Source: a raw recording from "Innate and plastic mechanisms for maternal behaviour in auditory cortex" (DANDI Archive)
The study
Mouse pups away from the nest emit ultrasonic distress calls, and virgin females can learn to retrieve them while co-housed with a mother and litter. The authors imaged calcium in excitatory or inhibitory neurons of the auditory cortex of female mice during pure tones, recorded pup calls, and calls morphed to be faster or slower. They ask how much of the cortex's sensitivity to pup calls is innate, and how experience and oxytocin shape it.

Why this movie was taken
It is one of many recordings, made to compare responses before and during co-housing. Mouse NV115 (C57BL/6) is a pup-naive virgin female at baseline. Two-photon imaging in vivo of a calcium indicator (type not recorded) in excitatory neurons; a cell brightens as calcium rises with firing. Pup calls with changed inter-syllable interval were played; the session name includes '71b', listed as a prototypical call. Sound times are not stored. One grey panel, 232 frames about 0.26 s apart, 0 to 59.14 s, an excerpt (raw frames 443-676 of 1220). Running mean of 3 frames (0.8 s), which blurs fast changes; light smoothing; fixed contrast, gamma 0.7. No motion or bleaching correction; scale not recorded; the picture may be rotated or mirrored. The excerpt was not chosen for its content and may be uneventful.

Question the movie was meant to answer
Which excitatory neurons, if any, change brightness while tempo-morphed pup calls are played to a naive female, and when and how do they change?

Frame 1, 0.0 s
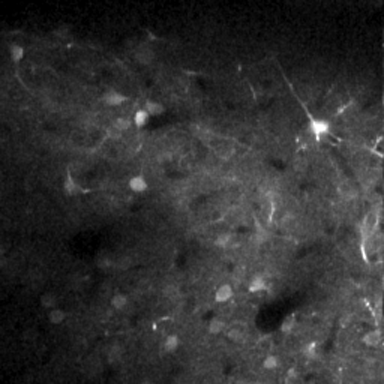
This is the auditory cortex of a pup-naive female, where excitatory neurons receive sound-driven input from the thalamus and neighbouring cortical cells, while local inhibition, unlabelled here, keeps their firing sparse. When such a neuron spikes, calcium enters through voltage-gated channels and the indicator brightens, then fades over one to several seconds, depending on the indicator and on how long the cell fired. Pup calls are trains of syllables repeating several times a second. Changing the gap between syllables tests whether these cells prefer the natural tempo before any maternal experience. With 0.8 s averaging, a response would appear as a swell to a whole call, not to each syllable.

The labelled population is scattered: perhaps two dozen cell bodies, probably in layer 2/3, sit in a faintly glowing neuropil of fine dendrites and axons. Blood vessels carry no indicator, so they leave dark gaps, the largest beside a pair of moderately bright somata. One neuron far outshines the rest, its soma and several dendrites filled, and a beaded process elsewhere may be an axon or a varicose dendrite. A single frame cannot separate firing from high resting calcium, heavy expression or poor cell health, so this serves as the baseline; most somata are dim, which is compatible with sparse firing.

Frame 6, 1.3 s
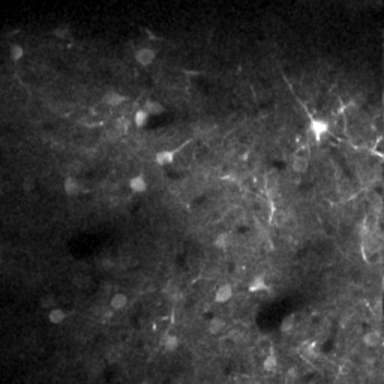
Several excitatory neurons load with calcium within about a second, so this looks like a small volley of firing. A neuron near the centre is barely visible at first, reaches half its rise by 0.8 s and stands out with a thick dendrite at 1.3 s, close to three times its resting brightness. Spikes opening voltage-gated calcium channels fill soma and dendrite at this pace. Over the same second, ring-like somata light up at the top of the field and below the brightest neuron, their dark centres probably nuclei with little indicator. New dendrites light around the brightest neuron, and the surrounding neuropil swells by roughly a tenth, as many thin neurites would if they were active together.

Not everything rises. The left-hand cell begins to fade and its processes go first, as expected in thin dendrites, while a beaded process at the right edge dims. Depth movement could also swap processes, but the capillary gaps and round, inactive somata keep their sharpness and brightness, so firing is the better reading. Sound times are not stored, so this volley cannot be tied to a call.

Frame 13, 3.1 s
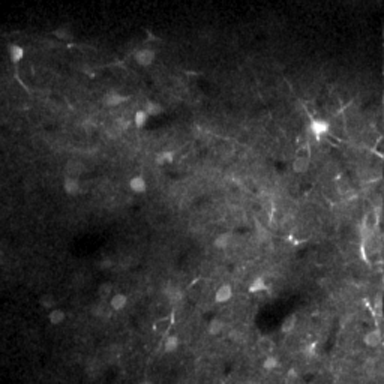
The volley of activity subsides and one new cell joins in. The central neuron that lit up in the first second starts to dim from about 1.5 s, its thick dendrite losing signal before its soma, as calcium is pumped out faster from a thin process with much membrane for its volume. The neuropil falls back with it, and the thin branches around the brightest neuron fade.

At the far upper left, another neuron stays dim until about 2.3 s, reaches half its rise at 2.6 s and is bright with its process by 3.1 s. That soma and process rise together on an unchanged outline fits a spike burst. A pair of bright varicosities below the central dendrites also lights between 2.6 and 3.1 s, and the beaded process at the right edge brightens again; these may be active axons or dendrite pieces whose cell bodies lie out of the plane.

The capillary gaps and the inactive round somata do not change, so cells are switching on and off within one stable section. The brightest soma is at the display limit, and any change in it would be hidden.

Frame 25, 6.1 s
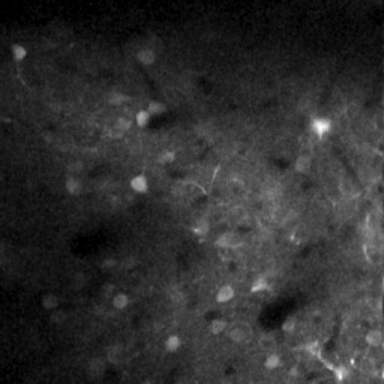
Most of the active neurons are now clearing calcium, while one new cell fires. The upper-left neuron and the central neuron fade steadily, the paired varicosities dim, and the brightest neuron loses its dendrites bit by bit while its soma stays near the display limit. Thin dendrites empty sooner than a cell body, and this soma was probably so loaded that it remains saturated. With its branches and neuropil darker, narrow bands beside it, probably unlabelled capillaries, stand out more clearly.

At lower right, a bright body and the branched process joined to it rise together, both reaching half their peak at about 5.8 s. The soma roughly triples its resting brightness by 6.1 s. Simultaneous filling of soma and dendrite is what a spike burst with back-propagating spikes would give. A smaller rise of a few tenths occurs near 4 s in the round soma by the left vessel, and a dim cell low in the centre also brightens near 5.6 s.

Several round somata hold steady and the neuropil is at a low ebb. These scattered events show individual neurons firing at separate times, without evidence that a call drove them.

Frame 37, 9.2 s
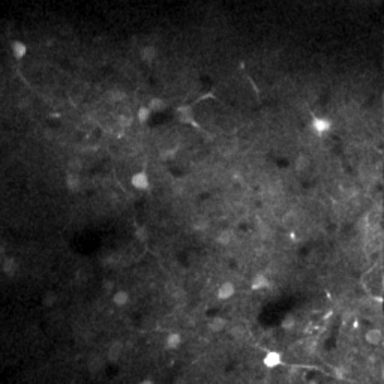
Two excitatory neurons now load strongly with calcium. The low, round soma holds steady until 7.7 s, passes half its rise at 8.4 s and reaches the display limit by 8.7 s, with fine processes visible. A burst of spikes can do this, and several nearby somata do not share the rise. Beside the vessel near the paired somata, another neuron emerges from near darkness: its soma and dendrites reach half their rise at about the same time, near 7.8 s, and continue up to 9 s. The dendrites look earlier only because they become contrasty against the background before the soma does.

The upper-left neuron fires again near 8.5 s, and varicose neurites light beside the lower vessel. The branched cell at lower right meanwhile fades within about three seconds, as its calcium is cleared.

The tissue does shift sideways by a small fraction of a soma's width between about 6 and 8 s, probably a brief body movement, which could alter the thinnest neurites. The round somata and capillary gaps come through essentially unchanged, so it cannot explain neurons brightening severalfold. Without sound times, none of these rises can be tied to a pup call.

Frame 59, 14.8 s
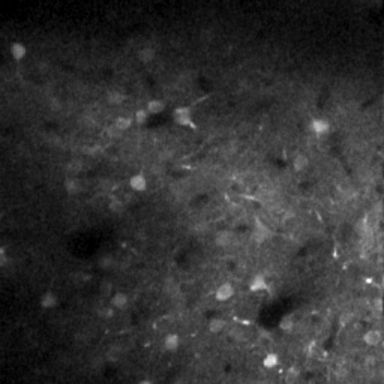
The low, round neuron stays heavily loaded with calcium, which points to a sustained or repeated burst. Its processes are gone by 10.2 s while its soma remains at the display limit until about 11.5 s, then falls, with a brief recovery near 14.6 s. Thin dendrites empty first because they have more membrane for their volume, so this order needs no movement.

The neuron beside the upper vessel fires again near 11.5 s: its soma brightens by more than its earlier gain and then begins a slow decline. A ring-like soma below the brightest neuron of the opening lights at almost the same moment, and that bright neuron itself falls from its peak to a dimmer level after 10 s. A pyramidal-shaped neuron right of centre has a short rise near 9.7 s, then fades, and the triangular neuron above the lower vessel brightens modestly near 12 s. A dim soma at lower left also rises.

The neuropil swells by about a tenth near 9.5 s, so part of this activity is shared, although the somatic rises remain staggered. A small sideways step near 10.8 s coincides with a brief dip in several cells and probably is movement; it is over within about a second.

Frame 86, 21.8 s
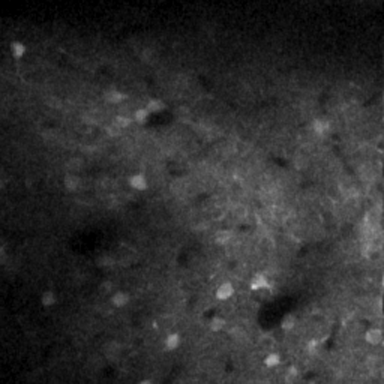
The network is comparatively quiet, and most of what happens is calcium clearance. The neuron beside the upper vessel dims along an exponential-like course with a time constant of about six seconds; its soma becomes hard to see by 20.5 s because its resting brightness is barely above the background, as before it fired. The neuron that was brightest at the start decays at a similar rate to a diffuse patch, and the low round neuron does the same after a brief extra rise near 16 s. Three cells fading smoothly at similar rates fit indicator and calcium kinetics after bursts.

Two smaller events interrupt this. Fine dendrites beside the formerly brightest neuron light at 15.9 to 17.2 s while its soma keeps falling, so they may belong to another cell or carry local dendritic calcium. Near 19.7 s the upper-left cell brightens within about half a second and shows long, thin branches by 20.5 s, as a burst spreading into its dendrites would.

The round somata and capillary gaps hold steady. Few neurons rise in this stretch, although calls may have been playing; sparse responses, or none, would both look like this.

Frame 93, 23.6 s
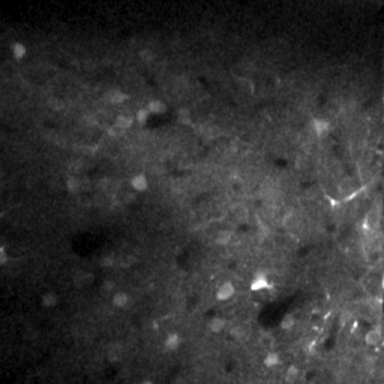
A local group of excitatory processes becomes active in the right half of the field. The triangular neuron above the lower vessel leads: its lower edge passes half its rise at about 22.0 s and the rest of its soma at 22.5 s, reaching the display limit by 23 s, nearly double its resting brightness. A spike burst could produce this, while its round neighbour, equally well focused, stays steady.

A V-shaped process, probably a branching dendrite whose soma lies near or outside the plane, follows: faint at 22.5 s, half risen by 23.3 s and still climbing. Varicose fragments light beside the lower-right vessel, and the surrounding neuropil on that side brightens by several per cent. This clustering suggests a few neighbouring cells sharing input, and the varicosities may be their axons or dendrites.

The brightest neuron of the opening gains a little signal, while the upper-left cell loses its process as calcium clears. A small sideways step near 21.8 s precedes these changes, perhaps a body movement, but the somata and capillary gaps stay sharp afterwards. Arousal linked to movement can also raise cortical firing, so the coincidence does not make the rises artefacts.

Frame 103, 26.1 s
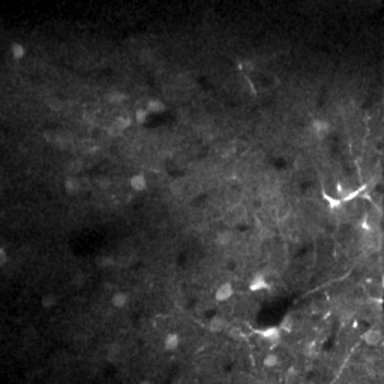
One neuron beneath the lower-right vessel shows an unusually clear dendrites-then-soma sequence. Its thin branches reach half their rise by about 24.6 s, and its cell body only at 25.4 s, becoming prominent by 26.1 s at about five times its resting brightness. The section itself does not change, so the order is probably physiological: thin dendrites gain calcium quickly for their volume, and synaptic or dendritic spikes may precede or outlast the somatic burst. The 0.8 s averaging blurs the interval, and some of the branches might belong to a neighbour.

A long, smooth neurite, probably a dendrite, lights along much of its length beside the vessel by 24.8 s. Where it skirts the vessel's dark tail, its glow makes the tail seem shorter. The V-shaped process climbs to the display limit and gains prongs and a side branch, supporting its identity as a branching dendrite filling with calcium.

The triangular neuron declines modestly from its peak, as clearance would give, while its round neighbour stays steady. Neuropil in the right and lower field rises by several per cent near 24.6 s, so the activity here is regional more than field-wide.

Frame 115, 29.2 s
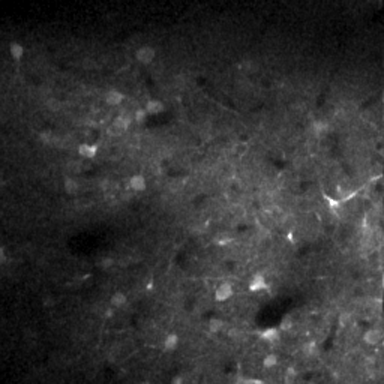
Most of the right-hand activity is being cleared while a new cell fires at upper left. Below the paired somata, a cell body is at most a faint smudge until 28.7 s, passes half its rise near 29.2 s and heads toward three times its resting brightness, while the somata around it barely change. So fast a rise on a fixed outline is what a spike burst gives. A ring-like soma at the top brightens more modestly near 28 s, and a small lower-left soma flickers near 27.9 s. A bright dot right of centre, probably a varicosity or a short piece of dendrite, also grows during this interval and may mark an active neurite of a cell outside the plane.

The long neurite beside the lower vessel fades by 27.6 s, and the neuron beneath that vessel loses its processes before its soma dims with a time constant of about six seconds. That is the order expected when calcium is extruded from thin processes faster than from a cell body. The V-shaped dendrite stays near the display limit until almost 29 s, then starts down.

The triangular neuron remains above rest six seconds after its rise, consistent with slow clearance, continued firing, or both.

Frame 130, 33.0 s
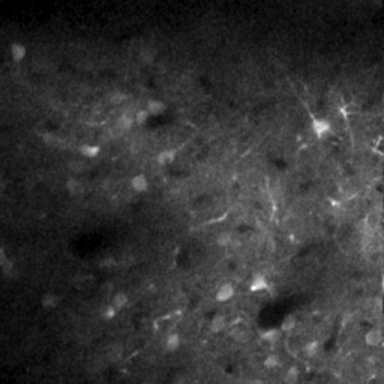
Excitatory neurons fire at staggered times, and the cell that was brightest at the start becomes active again. It is a diffuse patch until about 31.7 s, regains a pointed soma by 32.3 s and is bright with its long oblique dendrite at 33.0 s. Star-like branches beside it reach half their rise at almost the same time, so they are probably dendrites of this neuron or of a partner driven by the same input. Their glow covers the neighbouring capillary band. A central soma with an oblique dendrite, the one that lit in the first second, gives a smaller, shorter rise near 32.5 s at exactly its old place.

Earlier, a small soma at lower left brightens sharply at 30.5 s to several times its resting level, then dims with a time constant of about three seconds. A far-left soma also rises near 29.4 s. The upper-left cell that fired at 29.2 s gets a second boost near 31.3 s before decaying, which explains why it stays bright for over three seconds: it fired more than once.

The V-shaped dendrite fades as calcium clears. Fixed positions and outlines across these repeated events argue for firing within a stable plane.

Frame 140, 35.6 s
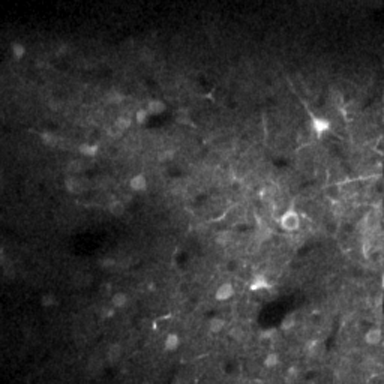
A neuron right of centre switches from silence to strong firing. Its ring is faint at 34.8 s, strengthens at 35.3 s and is bright with short processes by 35.6 s, still climbing. The dark centre is probably the nucleus, from which many calcium indicators are excluded. The ring brightens along the same outline, as calcium loading would do. A long, straight neurite to its right and a thin vertical one above it light over the same second, and may be processes of this cell or of others recruited together.

Just before, the brightest neuron of the opening reaches the display limit by 33.8 s and stays there, while the star-like branches beside it peak near 33.5 s and fade within about a second. The faster loss in thin branches fits their large surface for their volume. The neuron beside the upper vessel gives a second, smaller event near 33.4 s, dendrites included, and the triangular neuron is boosted at about the same time. These near-coincident rises suggest shared input to several cells.

The central soma with the oblique dendrite and the small lower-left soma decline smoothly, as expected from calcium clearance.

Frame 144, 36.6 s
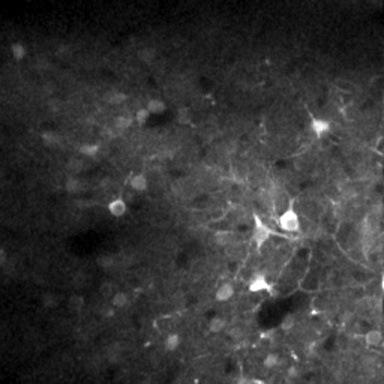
The most widespread burst so far sweeps the centre of the field: about a quarter of the pixels that are ever active brighten together near 35.8 s. The neuron right of centre reaches the display limit, at nearly four times its resting brightness, and its ring fills to a pear shape as its thick apical process loads; its centre stays dimmer, fitting an indicator largely kept out of the nucleus.

Neighbours join within a few tenths of a second. The pyramidal-shaped cell beside it more than doubles and shows thick dendrites by 36.1 s, the triangular neuron returns to the display limit, and a second ring-like soma by the left vessel, dark until now, appears with thin processes at 36.1 s. Long, branching fine neurites light above the lower vessel. The neuropil swells by roughly 10 to 20 per cent across the field, including parts far from these cells, while steady round somata hardly change, so this is probably a shared volley of activity.

The long straight neurite fades as the others rise, which only shows that its own brief event has ended. A pup call could recruit cells this way, but so could a spontaneous population event; the frames cannot choose.

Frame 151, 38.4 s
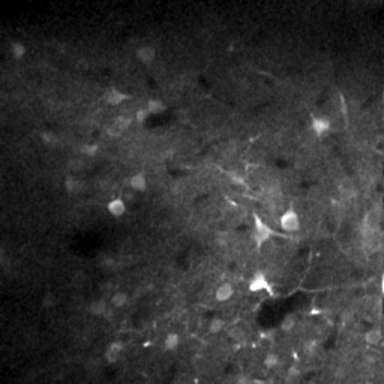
The volley of firing ends and the recruited neurons begin to clear calcium, thinnest parts first. The fine branches around the two central neurons thin out, while the pear-shaped soma stays near the display limit until about 38 s and then falls with a time constant of roughly four seconds. Its upper process fades sooner, as expected for a thinner compartment. The pyramidal cell beside it has dimmed only modestly. The ring-like soma by the left vessel loses its processes but stays bright, with another small rise near 38.1 s that adds to its cytoplasmic signal; its dim centre fills in, probably as out-of-nucleus glow and slow indicator entry raise the nuclear region.

A few cells fire late. The pyramidal neuron beside the paired somata brightens by about two thirds near 37 s, the ring-like soma at the top rises near 37.4 s, and an oblique dendrite with a pair of varicosities above the central neurons lights by 37.9 s. Dim somata and varicosities at lower left also rise.

The triangular neuron remains saturated. Late, staggered events after a shared burst fit local recurrent activity, though independent firing is equally possible.

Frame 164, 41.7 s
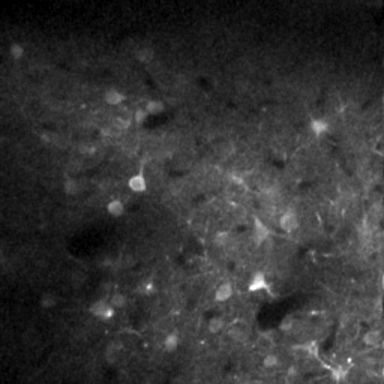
The neurons recruited near 36 s are still clearing calcium, and then a second group fires. The pear-shaped neuron and its pyramidal neighbour dim smoothly, the oblique dendrite thins and the long neurite above the lower vessel vanishes, all as expected when firing stops and thin processes empty first.

Between about 41.0 and 41.8 s several separated cells rise together. The soma above the ring-like cell by the left vessel brightens, its rim and upward process reaching half their rise at the same moment, 41.5 s; simultaneous loading of soma and dendrite suggests a spike burst. A small lower-left soma rises severalfold at 41.5 s, at the place where it fired near 30.5 s. At lower right, the branched neuron seen near 6 s lights again, its branch near 41.0 s and its soma by 41.8 s, about three times its resting level. The neuropil swells slightly at the same time.

At lower left, a pair of tapering processes with a bright tip emerges by 39.9 s, then only the tip remains, perhaps because a varicosity holds its signal longer than the thin shaft. These cells lie far apart, so a shared input is more likely than spread between neighbours.

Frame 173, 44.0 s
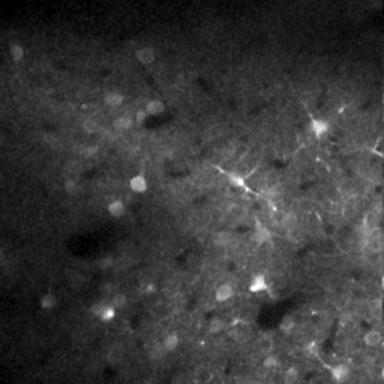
Another group of excitatory neurons fires, with the strongest neuropil swell so far. The central neuron on the oblique dendrite gains contrast from 43.0 s, reaches half its rise at 43.5 s and by 44.0 s has a bright soma with dendrites on both sides and an upward branch. A spike burst filling soma and dendrites would look like this. The neuron brightest at the start begins to rise again, half-way by 44.0 s, and regains its thin dendrites. The small lower-left soma gets a second boost near 43.5 s, and small rises occur in the upper-left cell and the top ring-like soma near 44.0 s.

The neuropil brightens by about 15 to 25 per cent across widely separated parts of the field at 44.0 s, while the steady round somata change little. Many thin processes were therefore probably active together, consistent with a population event.

Elsewhere, earlier events are ending. The pear-shaped neuron is back close to its resting level, the branched lower-right cell loses its arms before its soma, and the soma above the ring-like cell loses its upward process. The triangular neuron stays bright. Whether this shared event follows a call cannot be told.

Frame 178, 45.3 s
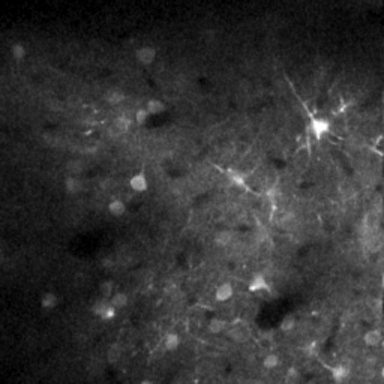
The shared event fades except in the neuron that was brightest at the start, which continues to load. Its soma reaches the display limit by about 44.5 s, its long dendrite lengthens, and several thinner dendrites fan out below it by 45.1 s. This is the same cell and the same oblique dendrite that lit near 33 s, so the spread into finer branches probably reflects a stronger burst. In cortical pyramidal neurons, high-frequency firing or strong dendritic input carries calcium signals further into the dendrites than sparse spikes do (PMC6974354).

The central neuron dims from about 44.5 s and loses half its gain in little more than a second, a fast transient for this field, as a short burst would leave. A branched process beside it sharpens as it fades, probably another cell's dendrite with its own timing. The neuropil falls back over the same second. The triangular neuron dims as well, as calcium clears; its lower edge is brightest when loaded and so remains visible longest.

Neurite fragments near the paired somata and fine branches around a round soma low in the field light up while that soma itself stays unchanged, so those branches probably belong to other cells.

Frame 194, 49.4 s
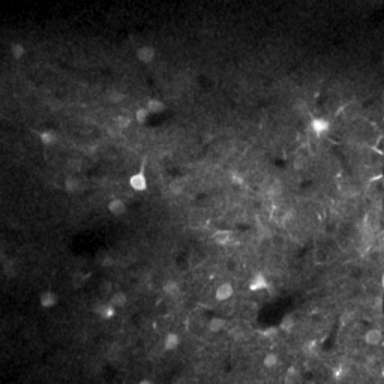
Individual neurons keep firing at different times as the last shared burst clears. The neuron brightest at the start gradually loses its dendritic fan while its soma stays near the display limit until about 49 s, again emptying thin branches first. A ring-like soma beneath it emerges by 48.1 s and declines by 49.4 s.

The soma above the ring-like cell by the left vessel gives a small rise near 46 s and then, between 48.9 and 49.4 s, one of its strongest, with a dimmer centre and a thick upward process. Rim and process brighten together at the same outline they had near 41.5 s, so this is probably the same neuron bursting again, while its round neighbour keeps fading. An upper-left cell lights with thin processes at about 48.5 s, and at 49.2 to 49.4 s the lower-right branched cell and the neuron beneath the lower vessel rise as well. Four separated cells thus become active within about a second, and the neuropil swells by about a tenth near 48 s.

The triangular neuron receives a small boost near 46 s. Fine branches low in the field and short neurites in the centre come and go around somata that stay unchanged.

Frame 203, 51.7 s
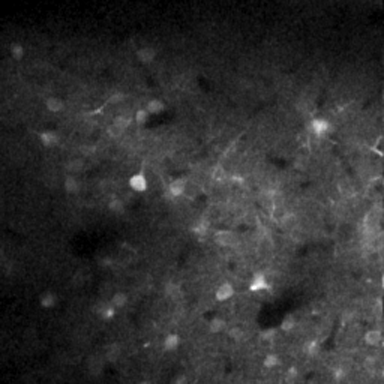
A brief, shared burst of activity passes through the centre and upper left. The soma right of the bright, ring-rimmed cell is barely visible at 49.4 s, reaches half its rise at 49.9 s and is bright with a dimmer nucleus-like centre at 50.2 s, two and a half times its resting level; it then fades with a time constant of only about two seconds. This is one of the cleanest transients in the recording: a fast rise and smooth decay on a fixed outline, as a short spike burst would give.

A long oblique dendrite and a bright pair of varicosities beside it light in the same half-second and fade with it, and an upper-left soma and a branched process near it join in. The neuropil swells by about 15 per cent at 50.2 s while steady round somata change much less, so many thin processes were probably active together.

The ring-rimmed cell peaks near 49.9 s and begins to fade, losing its upward process first; its centre fills in as the contrast between cytoplasm and nucleus falls. The triangular neuron stays bright. A common drive is likely, but it may be spontaneous or sound-evoked.

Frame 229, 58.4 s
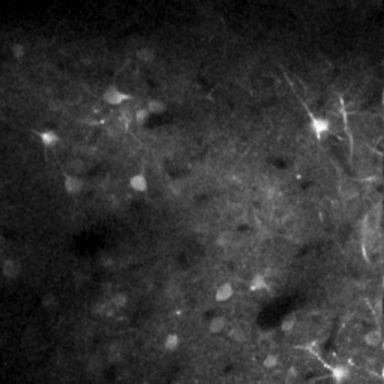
After a lull, several upper-left neurons and then cells on the right become active. The far-left neuron fires first, with a rise at 52.5 s and another near 57.5 s that leaves it close to its maximum. A pyramidal-shaped neuron beside the paired somata is at most a smudge at 55.0 s, passes half its rise at 56.0 s with its dendrites filled, peaks near 57.3 s and is dimmer by 58.4 s: a burst followed by calcium clearance. Bright varicosities and a faint ring-like soma next to it light near 57.3 s, so neighbouring cells or their axons are active too. The ring-rimmed cell shows a process below its soma, although the soma itself keeps declining.

The soma that flashed at 50.2 s is close to rest within about four seconds, as expected after one short burst. The neuropil is low until 55 s and the brightest neuron of the opening declines to its dimmest since 44 s.

That neuron then rises steeply near 57.9 s, together with its long dendrite and the separate neurite beside it, and the branched cell at lower right follows at 58.1 s. The triangular neuron dims. These repeat events return to the same outlines, which favours renewed firing.

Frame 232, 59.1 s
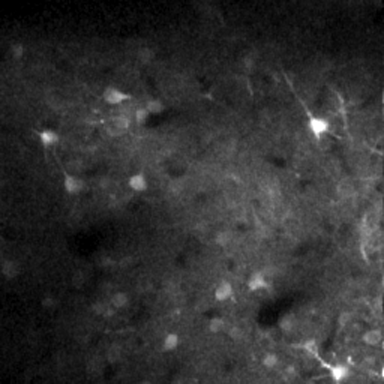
Several neurons are still loading with calcium as the excerpt ends. At the left, below the far-left neuron, a soma that had stayed dim rises between 58.4 and 59.1 s to nearly twice its resting brightness, with a thin process reaching toward the far-left cell. Soma and process fill together within half a second, as a spike burst would produce, and the two cells' nearness suggests shared input, though contact between them cannot be shown.

The neuron brightest at the start fills to the display limit, and its long dendrite remains visible; the separate neurite beside it is already fading, as thin processes do first. The lower-right cell also reaches the display limit with its thick dendrite bright. The ring-like soma left of the paired somata shows more evenly as the fine bright pieces beside it dim; it lies on the opposite side of the vessel from the neuron that fired there near 7 s, so it is a different cell. The triangular neuron recovers slightly.

The neuropil shows only a slight rise. Across the excerpt, many neurons give rises and decays of the kind firing produces, but with no sound times none can be called a response to a pup call.

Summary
Auditory cortical excitatory neurons fire in bursts; spikes admit calcium, filling soma and dendrites with indicator signal. The same capillary gaps and inactive round somata keep their place and sharpness from 0.0 to 59.1 s, so the section is stable and the cells that appear and vanish are most likely individual calcium events. Brief sideways shifts near 6 to 8, 10.8 and 21.8 s may alter thin neurites, but displacements of a few microns change somatic signals little (PMC7318612).

Typical rises take about half a second to two seconds, and decay constants are mostly 2 to 9 s. The upper-right neuron is bright at 0.0 s, decays to a diffuse patch and fires again near 33, 44 and 58 s. Others include a low round neuron (8.4 s), the triangular neuron (22.5 s), an upper-left cell (29.2 s), a pear-shaped cell with its pyramidal neighbour (35.8 s) and a central cell (43.5 s). Events are staggered but clustered more than chance would give. The largest wave is near 36 s, and the neuropil swells by roughly 10 to 25 per cent around 1.5, 9.5, 36, 44, 48 and 50 s while steady somata change much less. Shared input, spontaneous or sound-driven, is likely.

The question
Partly. The movie identifies at least twenty neurons or processes that change and times their rises to within about a second, but not whether calls drive them. The clearest single transients are the low round neuron (8.4 s), the upper-left cell (29.2 s), the pear-shaped cell (35.8 s) and the soma that flashed at 50 s; several round somata barely change. Cells rise in groups, near 1, 33, 36, 41.5, 44 and 49 to 50 s, yet the timing shows no reliable repeat period that could stand in for a stimulus clock. Without sound times, spontaneous and evoked firing cannot be separated, and tempo preference cannot be assessed. Other work reports pup-call-locked activity in left auditory cortex of mothers and experienced virgins but not naive virgins (PMC13321355, preprint), so unrelated ongoing activity would be no surprise. The 0.8 s averaging and display saturation limit onsets and amplitudes.

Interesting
1. The upper-right neuron and a forked process nearby rise together near 33, 44 and 58 s, but the fork fades within a second or so and the soma over several. The fork may belong to that cell, lit by back-propagating spikes. Fairly sure they covary; less sure they connect. Correlate raw traces and trace the neurites in a depth stack.

2. Beneath the lower vessel, thin branches reach half their rise about 0.8 s before the soma (24.6 against 25.4 s), whereas in the upper-vessel, lower-right and upper-right cells they rise at nearly the same time as the soma. A dendritic event leading the somatic burst is possible; so are branches of another cell. Low confidence. Test with fast multi-plane imaging and a static second label.

3. The triangular neuron stays well above its resting level for most of 22 to 55 s. Its trace shows repeated boosts near 22.5, 33.3, 36 and 46 s, so repeated firing explains much of this; slow clearance or poor health may add to it. Fairly sure of the boosts, unsure of the rest. Test with targeted electrical recording and imaging on later days.

